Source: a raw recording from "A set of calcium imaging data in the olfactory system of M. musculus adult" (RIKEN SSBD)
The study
Two-photon GCaMP imaging in living adult mice of olfactory sensory neurons and of mitral/tufted cell dendrites in olfactory bulb glomeruli, under controlled nasal airflow. Series vary airflow rate, odor, dilution, and periodic versus continuous airflow.

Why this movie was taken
It is one trial of many, not chosen for what it shows. A tracheotomized mouse expresses GCaMP3 (brighter when calcium rises), inferred to be in mitral/tufted dendrites. Odor: ethyl hexanoate 1:100 (inferred from the file label), for 12 s; onset about 55 s is inferred from other trials, so the end would be about 67 s. Artificial sniffing, one cycle per 0.6 s (inferred). Both panels show the same 346 x 24 µm strip, 0.66 µm per pixel. Top: fluorescence, gray, gamma 0.8, lightly smoothed. Bottom: dF/F against the 48-53 s mean, blurred 4 µm: black no change, red +30%, yellow +80%, white +150% or more (clipped), blue -25%, cyan -50%. 293 frames, 0.096 s apart, each the mean of 3 scans, 48.0-75.9 s of an 81 s recording. No motion or bleaching correction; detector offset not subtracted. No structures are labelled.

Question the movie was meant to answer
Does fluorescence in this strip change around the odor period, and if so where, when and in which direction?

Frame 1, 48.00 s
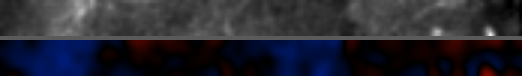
The strip most likely crosses several glomeruli of the olfactory bulb, the round neuropil units where axons of olfactory sensory neurons sharing one receptor type excite the apical tufts of mitral and tufted cells. Glutamate released there depolarizes the tufts, calcium enters, and GCaMP3 brightens. Periglomerular and short-axon cells shape this drive by inhibition within and between glomeruli, so an odor can raise calcium in some tufts and lower it in others. The tracheotomy separates nasal airflow from breathing, letting the experimenter impose sniffs, about one per 0.6 s, before ethyl hexanoate arrives near 55 s.

At present the tufts are at pre-odor baseline. Dense, finely textured fluorescence fits interwoven dendrites; the dark gaps are probably glomerular borders or vessels, and the few bright spots could be dendrites cut in cross-section or small somata. Calcium is not uniform: two broad territories sit modestly below their own 48-53 s mean, one of them ending sharply at a dark gap, while patches elsewhere sit slightly above. Such glomerulus-sized dips suggest ongoing activity, perhaps the trough of a sniff-locked rhythm, since one frame samples only about a sixth of a cycle. Noise or slight tissue movement could also contribute, especially around the bright spots, and one frame cannot separate these.

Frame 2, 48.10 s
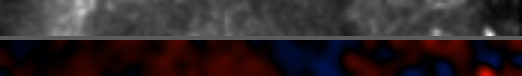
The first of the two dimmed territories is back at or just above its baseline within 0.1 s, while the second, ending at the dark gap, stays below its mean, though less so. The neuropil between them has drifted slightly above baseline. If this is calcium, tufts in neighbouring glomeruli are not moving together, as could happen when each receives a differently timed input from the imposed airflow and its own local inhibition.

The speed leaves two readings open. A rhythm with a 0.6 s cycle climbs from trough to peak in about 0.3 s, so one frame can span a third of the swing, and GCaMP3 can begin to brighten within 100 ms of dendritic firing. A small shift in focus from heartbeat or breathing could also lift a whole territory at once. Around the bright spots, rises sit right beside falls, which fits slight sideways movement better than signalling. The sniff-trough idea therefore stands but needs a repeat about every 0.6 s. Nothing here is an odor response, with odor expected only near 55 s.

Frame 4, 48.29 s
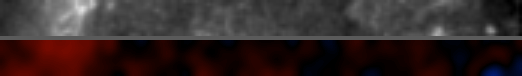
Calcium is probably rising together across the tufts of one glomerulus-sized territory, the brightest neuropil in the strip. It was near its mean at 48.10 s, reached roughly 10-15% above it by the next frame, then held. The rise covers bright and dimmer parts alike without a matching fall alongside, which fits shared input from receptor axons better than sideways movement: a slip of 0.7 µm would change this territory's mean by less than 1%. A focus shift remains possible.

This territory has now gone from below its mean to above it in about 0.3 s, half of the inferred sniff cycle, as a sniff-locked rhythm would. Airflow alone can drive some sensory neurons mechanically, but only a repeat near 0.6 s would support that here.

The territory ending at the dark gap has returned almost to baseline without overshooting, so any rhythm is weaker or later there. The bright spot beyond it flips from above to below its mean while shifting shape, which points to movement.

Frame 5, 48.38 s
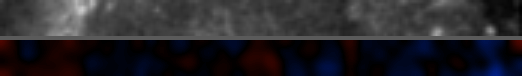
Calcium in the tufts of the brightest territory is probably past its peak and falling, from roughly 10-15% above the mean to only a few percent within 0.1 s. The fall follows the rise by about 0.2 s and is about as steep, so the excursion looks like one smooth swing at the pace of a sniff cycle. This is quick for GCaMP3 but possible after a brief drive: the purified sensor loses half its bound calcium in about 0.13 s at 37 °C, against 0.46 s at 20 °C (PMC4630588).

Neuropil across much of the rest of the strip dips slightly below its mean in the same interval, including beyond the dark gap, with one small patch mid-strip going the other way. A shared downturn is what one airflow cycle ending could produce across several glomeruli. The bright streaks in the fading territory stay in place, so sideways slip is unlikely; a small change in focus, perhaps from heartbeat or breathing, is not excluded.

One swing does not make a rhythm, and a second trough near 48.6 s would be the test. An odor response must exceed or outlast this change of about 10%.

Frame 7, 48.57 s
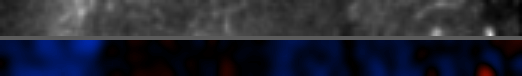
The brightest glomerulus-sized territory has swung back to a trough, about 10% below its mean, with most of the fall by 48.48 s and a slightly deeper dip now. The neuropil ending at the dark gap is modestly low again too, while the tissue between the two, which dipped briefly, is back near baseline. This resembles the 48.00 s pattern, 0.57 s later and close to one inferred sniff, so the test set at 48.38 s is met once: there is one possible repeat.

The tufts may be receiving a pulse of receptor-axon input each time the airflow passes over the epithelium, with calcium falling between pulses. The rhythm need not be neural, though. Beyond the gap, a curved process, probably a dendrite, has become clearer while the bright spot past it strengthens and elongates, so some movement of the imaged tissue is present. Breathing through the tracheal opening could move the tissue at a similar rate; more cycles are needed to separate these.

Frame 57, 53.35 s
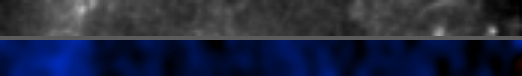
The tufts are still in their pre-odor state, and they now follow a steady rhythm at the pace of the imposed sniff. The brightest territory has peaked eight times since 48.8 s, on average every 0.60 s. In the last cycle fluorescence climbs from a trough about 11% low at 52.78 s to about 7% above its mean by 52.97-53.06 s, then sinks to a similar trough now.

Airflow may be stimulating mechanosensitive receptor neurons, whose axons excite the tufts each sniff; in other mice, receptor-axon terminals and mitral and tufted cells lock to the sniff without odor, partly through mechanosensation (PMC7378796). Neuropil beyond the dark gap peaks about 0.1 s before the brightest territory and swings about a third as much, as differently timed or weaker glomerular inputs could do. Sideways movement is an unlikely source: landmarks shift by no more than about 0.15 µm with the sniff, whereas a 0.7 µm slip would change the territory's mean by less than 1%. Focus movement remains possible. An odor response must outlast or enlarge this cycle.

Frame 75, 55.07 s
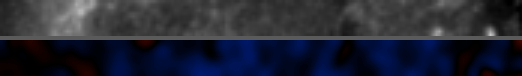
The tufts are still following the sniff-paced rhythm, with no odor response yet. In the brightest glomerulus-sized territory, fluorescence bottoms out about 14% low at 54.59 s, climbs over about 0.3 s to roughly 7% above its mean at 54.88 s, and is back near the mean now. That trough comes 1.24 s after the one at 53.35 s, or two cycles of 0.62 s, so the rhythm keeps time with the imposed airflow.

Neuropil beyond the dark gap again leads by about 0.1 s: it recovers while the brightest territory is still at its trough, and is already slightly below its mean by 54.98 s. A repeated lead suggests glomeruli receiving airflow-driven input at different phases, though tissue tilting with each cycle could also produce it. The gap's edge has sharpened since 53.35 s, so some movement is present.

The 54.88 s peak precedes the inferred odor onset and roughly matches earlier peaks. Odor must still reach the epithelium and be transduced, so the coming sniffs are the test.

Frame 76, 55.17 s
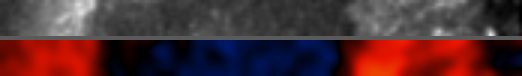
The odor response has probably begun: tufts in two separate territories brighten together within 0.1 s. The brightest territory goes from near its mean to about 23% above it, and the neuropil beyond the dark gap goes from slightly below its mean to about 25% above, reaching 35% in places. This exceeds earlier swings and comes when the rhythm should be nearing its trough in the brightest territory, so another sniff peak is unlikely.

Ethyl hexanoate has probably recruited receptor neurons whose axons converge on these glomeruli, and their glutamate drives mitral and tufted cells to fire nearly in synchrony. Both rises stop at sharp borders, and the neuropil between stays slightly low as before, so input appears glomerulus-specific. That dip is not new, so it is no evidence of lateral inhibition. A focus shift would hardly brighten only these territories. A delay of only 0.17 s is short for odor delivery and transduction, so the inferred onset may be slightly late.

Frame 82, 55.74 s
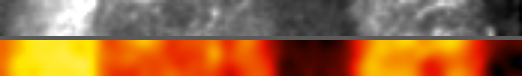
The odor response has spread to a third territory, the tissue between the first two: its tufts begin rising at 55.26 s, peak near +65% by about 55.55 s and fall to roughly +45%. It was not unrecruited at 55.17 s but about 0.1 s late. Fine processes and a compact spot, perhaps a small soma, emerge within it.

Each territory has its own time course. Neuropil beyond the dark gap, which led before odor, peaks near +75% at 55.36-55.45 s, with its brightest parts near +90%, sags to about +50-55%, then turns up slightly at 55.74 s, perhaps the next sniff. The brightest territory climbs for about 0.5 s and holds near +85-90%. Different receptor affinities and local inhibition could stagger them this way.

The band before the gap's edge is also briefly excited: it rises about 20% by 55.45 s and is down to about +8% now. The rise is even across the band and fades faster than in either neighbour, so a short response of its own tufts, perhaps cut off by inhibition, fits better than stray light. A curved process sharpening beyond the gap suggests that some focus change accompanies the response.

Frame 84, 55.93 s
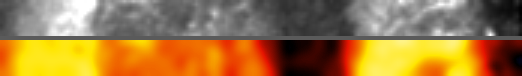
The tufts are probably receiving their second odor-laden sniff. Neuropil beyond the dark gap climbs from about +60% to nearly +85% by 55.83 s and edges higher by 55.93 s, topping its first peak. The middle territory first dips slightly, then recovers to about +50%. These rises repeat the first sniff's order, beyond-gap tissue first and the middle about 0.1 s later, roughly 0.6 s on. Each inhalation probably delivers a new volley of receptor-axon input, confirming the upturn suspected at 55.74 s.

The brightest territory stays near +85-90% without a clear second step; its input may be steadier, or calcium and the slow sensor may bridge the sniffs.

The band by the gap falls to near baseline while its neighbour brightens, which again speaks against stray light. Lateral inhibition is possible, but both flanking borders shift slightly in the same direction and the curved process looks longer, so movement could contribute. The weaker patch beneath that process is the compact bright spot, whose high resting fluorescence shrinks the fractional change; its absolute rise is close to that of its surroundings, so it need not be a less driven structure.

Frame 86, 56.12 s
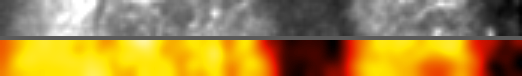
The second odor-laden sniff is now driving mainly the middle territory, whose tufts climb from just over +50% to about +65% by 56.03 s and +75-80% by 56.12 s. Neuropil beyond the dark gap holds near +90% until 56.03 s, then drops to about +75%. Its high plateau comes about 0.57 s after the first, and the middle territory is again late, so the staggered order survives a second cycle. A single drift in focus would not readily raise one territory while lowering the other; glomerulus-specific input timing, shaped by local inhibition, explains this better.

The middle tufts already match or slightly exceed their first peak, so no adaptation shows there yet; new calcium entry is probably adding to a residue from the first sniff. The brightest territory stays near +80-85%, still without clear steps.

The weak band regains up to about 10% while both neighbours remain strongly active, weakening my lateral-inhibition suggestion; its changes are within flicker.

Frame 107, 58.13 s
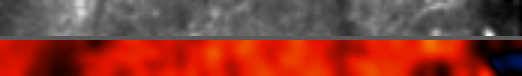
The odor response has been redistributed among glomeruli rather than simply fading. The band beside the dark gap, only briefly and weakly excited at the first odor-laden sniff, is probably a fourth glomerulus that now fires strongly. Its tufts are near baseline at 57.55 s, reach about +60% by 57.84 s, and still hold about +35% at the same sniff phase one cycle later, so most of the recruitment falls within this sniff. Release from inhibition, lower receptor affinity or slow odor build-up could delay it.

The middle territory shares that upturn. Its sniff peaks had dropped from about +75% to +40% by 56.7 and 57.3 s, with a low near +20% at 57.0 s, then its tufts return to about +55% at 57.84 s, together with the band. A steady decline through receptor adaptation would not do this; a change in shared inhibition might.

Tufts of the brightest territory have meanwhile lost most of their response, from about +85% to roughly +10% in the core, dimming in sniff-paced steps. Receptor adaptation or inhibition could explain this. Focus change alone is unlikely because nearby fine processes keep their positions. Beyond-gap neuropil still leads, peaking near +60% at 57.65-57.75 s.

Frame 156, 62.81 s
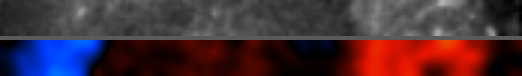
The odor response has narrowed to one glomerulus-sized territory, while calcium in another is suppressed. The band beside the gap and the middle territory fire together at two more sniffs, with the band reaching +60% at 58.42 s and both near +35% at 59.08 s, and are back near baseline by about 59.9 s. Over the same sniffs the formerly brightest territory falls through its pre-odor baseline, near 58.9 s, and its core now sits about 25% below it.

This suppressed glomerulus keeps little of its rhythm, about 1-2% either way against 10% before odor, though the middle territory still swings about 5%. Tissue or focus movement paced by the sniff should have continued, so the earlier rhythm was probably mostly calcium from airflow-driven or spontaneous firing that is now shut down. Inhibition by periglomerular and short-axon cells, or adapted receptor input, could do this; in other mice, stronger odor drive brings stronger suppression in a subset of mitral/tufted glomeruli (PMC11908152). Bleaching or focus drift may contribute, but the sharp border argues against either as the whole cause.

Neuropil beyond the dark gap still follows each sniff, rising from about +23% to +52% by 62.52 s and falling to +27% now, so the odor has not run out.

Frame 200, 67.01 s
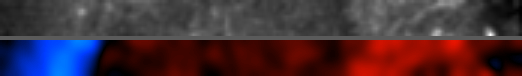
Ethyl hexanoate is still driving the tufts beyond the dark gap with each sniff, though somewhat more weakly than four seconds ago. In this last cycle before the inferred odor end, they rise from about +15% to +40% at 66.73 s and return to just under +20% now. Earlier they peaked near +50% from just over +20%, and peaks and troughs have both sunk gradually, so slow receptor adaptation or growing inhibition is possible. The current low is the cycle's trough, not evidence that odor has gone.

The formerly brightest territory has sunk slightly further, to about 25% below its pre-odor mean and 30% in its core, barely following the sniff. Suppression this steady suggests ongoing inhibition or lost excitatory drive; recovery after odor would argue against bleaching.

The middle tufts and late-recruited band swing from near baseline to about +10-12%, peaking 0.1-0.2 s after the beyond-gap tissue. They probably still receive weak sniff-locked input, about the size of the pre-odor rhythm or a little larger, so lasting inhibition seems less likely there.

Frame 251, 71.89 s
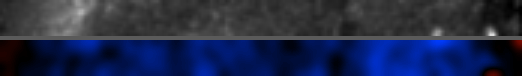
The odor has ended, and its removal sets off a new response in one glomerulus. Tufts beyond the dark gap give their last volley at 66.73 s, lose their odor drive, reach baseline by about 67.5 s and then stay about 12% low. The band beside the gap instead becomes active: it pulses at 67.4, 68.07, 68.64 and 69.21 s, about one pulse per sniff and up to +15%, while every neighbour is at or below baseline. Release from inhibition as the odor leaves is a likely cause; in other mice a subset of mitral and tufted cells responds to falling odor concentration (PMC6397952). By 70 s the band is quiet again.

The suppressed glomerulus recovers in stages. Its core rises from about 30% to 17% below baseline by 68.4 s, slips back to about 25% below near 69.3 s, then regains a sniff-paced swing of about 4% either way, under half its pre-odor size. Peaks at 70.83 and 71.41 s climb toward baseline, and it is only about 4% low now. Recovery after odor argues against bleaching as the main cause of the suppression. The returning peaks fall about 0.35 s later in the sniff than before odor, so the renewed drive may differ from the old one.

The middle tufts are nearly 10% low; a dip this widespread could reflect bleaching or focus drift.

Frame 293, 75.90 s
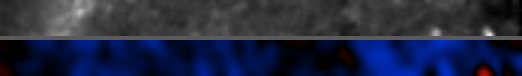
The formerly suppressed glomerulus has regained sniff-paced activity, but with new timing. Its tufts peak seven times since 71.89 s, about every 0.6 s, reaching or slightly exceeding the pre-odor mean and dipping to about 10-13% below it between peaks. The swing is a little over half its pre-odor size. In the last cycle they bottom out at 75.42 s, are near the mean by 75.61-75.71 s, and are dipping again now.

These peaks fall about 0.35-0.4 s later in the sniff than before odor. The weak rhythms beyond the gap and in the middle territory keep their original phase, so the sniff clock has not shifted. This glomerulus may have lost its early airflow-driven input, or early inhibition may still hold its tufts down until late in the cycle. Bright spots beyond the gap slide together by about 2 µm in the last second, but such slides do not recur with each sniff, so tissue movement is a poor explanation for the rhythm.

Tufts beyond the dark gap, which followed odor longest, have barely recovered: they stay about 10-15% low with little modulation. Nearly nine seconds after the inferred odor end, this could reflect adapted receptor axons or lingering inhibition. Bleaching or focus drift could contribute, but uniform bleaching would not leave the neighbours nearer baseline. The middle tufts are mostly within 10% of baseline.

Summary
Receptor axons excite mitral and tufted dendrites in glomeruli, while local interneurons shape that drive by inhibition. From 48 to 55 s the tufts sat near baseline with a steady 0.60 s rhythm matching the imposed sniff, about 10% either way in the brightest territory and 3-4% elsewhere. At 55.17 s calcium rose in the brightest territory and beyond the dark gap, and the middle territory followed about 0.1 s later. Later sniffs brought further volleys. The territories then diverged. The brightest held near +85% at first, crossed baseline near 58.9 s, and lay about 25% low (30% in its core) by 67 s with its rhythm almost gone. The band beside the gap rose about 20% at the first sniff, fell back, then fired strongly with the middle territory from 57.8 to 59.1 s. Beyond-gap tufts followed every sniff until about 67.2 s, then stayed 10-15% low. As odor left, the band fired again in sniff-paced pulses from 67.4 to 69.2 s. The suppressed glomerulus recovered in stages; its rhythm returned from about 70.5 s and it reached baseline at 72.0 s, peaking about 0.35-0.4 s later in the sniff than before.

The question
Yes, fluorescence changes around the odor period, and the movie answers this clearly for the large effects. Increases begin at 55.17 s in two territories, reach the middle within 0.2 s and briefly touch the band, which responds fully at 57.84 s. Decreases appear in the formerly brightest territory from about 58.9 s and, after odor, beyond the gap. One increase follows odor: the band's pulses at 67.4-69.2 s. About 12 s of elevation beyond the gap supports the inferred odor times, and two other trials of the same label show the same main pattern. The answer is partial for slow changes under about 10%, where focus or bleaching matter, and for cause: with no odor-free control or recording of the receptor axons, inhibition cannot be separated from lost input.

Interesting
1. One glomerulus switches from strong excitation to suppression while its neighbour still follows the odor. Interneuron inhibition may overtake adapting receptor input. I am confident of the switch, which recurs in both other trials, less of its cause. Imaging receptor axons in the same glomeruli, then blocking GABA receptors locally, would separate these.

2. The band beside the gap fires in bouts: at odor onset, strongly near 58 s, and again after odor ends. The strong bout comes at other times in the other two trials (about 61.8 s in one, 56.3-57.4 s in the other), which argues against low affinity or slow odor build-up and favours tufts held near threshold by inhibition; the pulses after odor recur in all three. I am fairly confident that it is a separate unit. Repeat trials with local GABA block and anatomical mapping would test this.

3. The suppressed glomerulus changes its place in the sniff. It trails beyond-gap tufts by about 0.1 s before odor but by 0.4-0.5 s when its rhythm returns, in all three trials, while the others keep their phase. Its early drive may be lost or inhibited, leaving a later one. I am confident of the shift, not of its cause. Recording airflow with receptor-axon imaging, and longer recovery, would show whether and how the old timing returns.

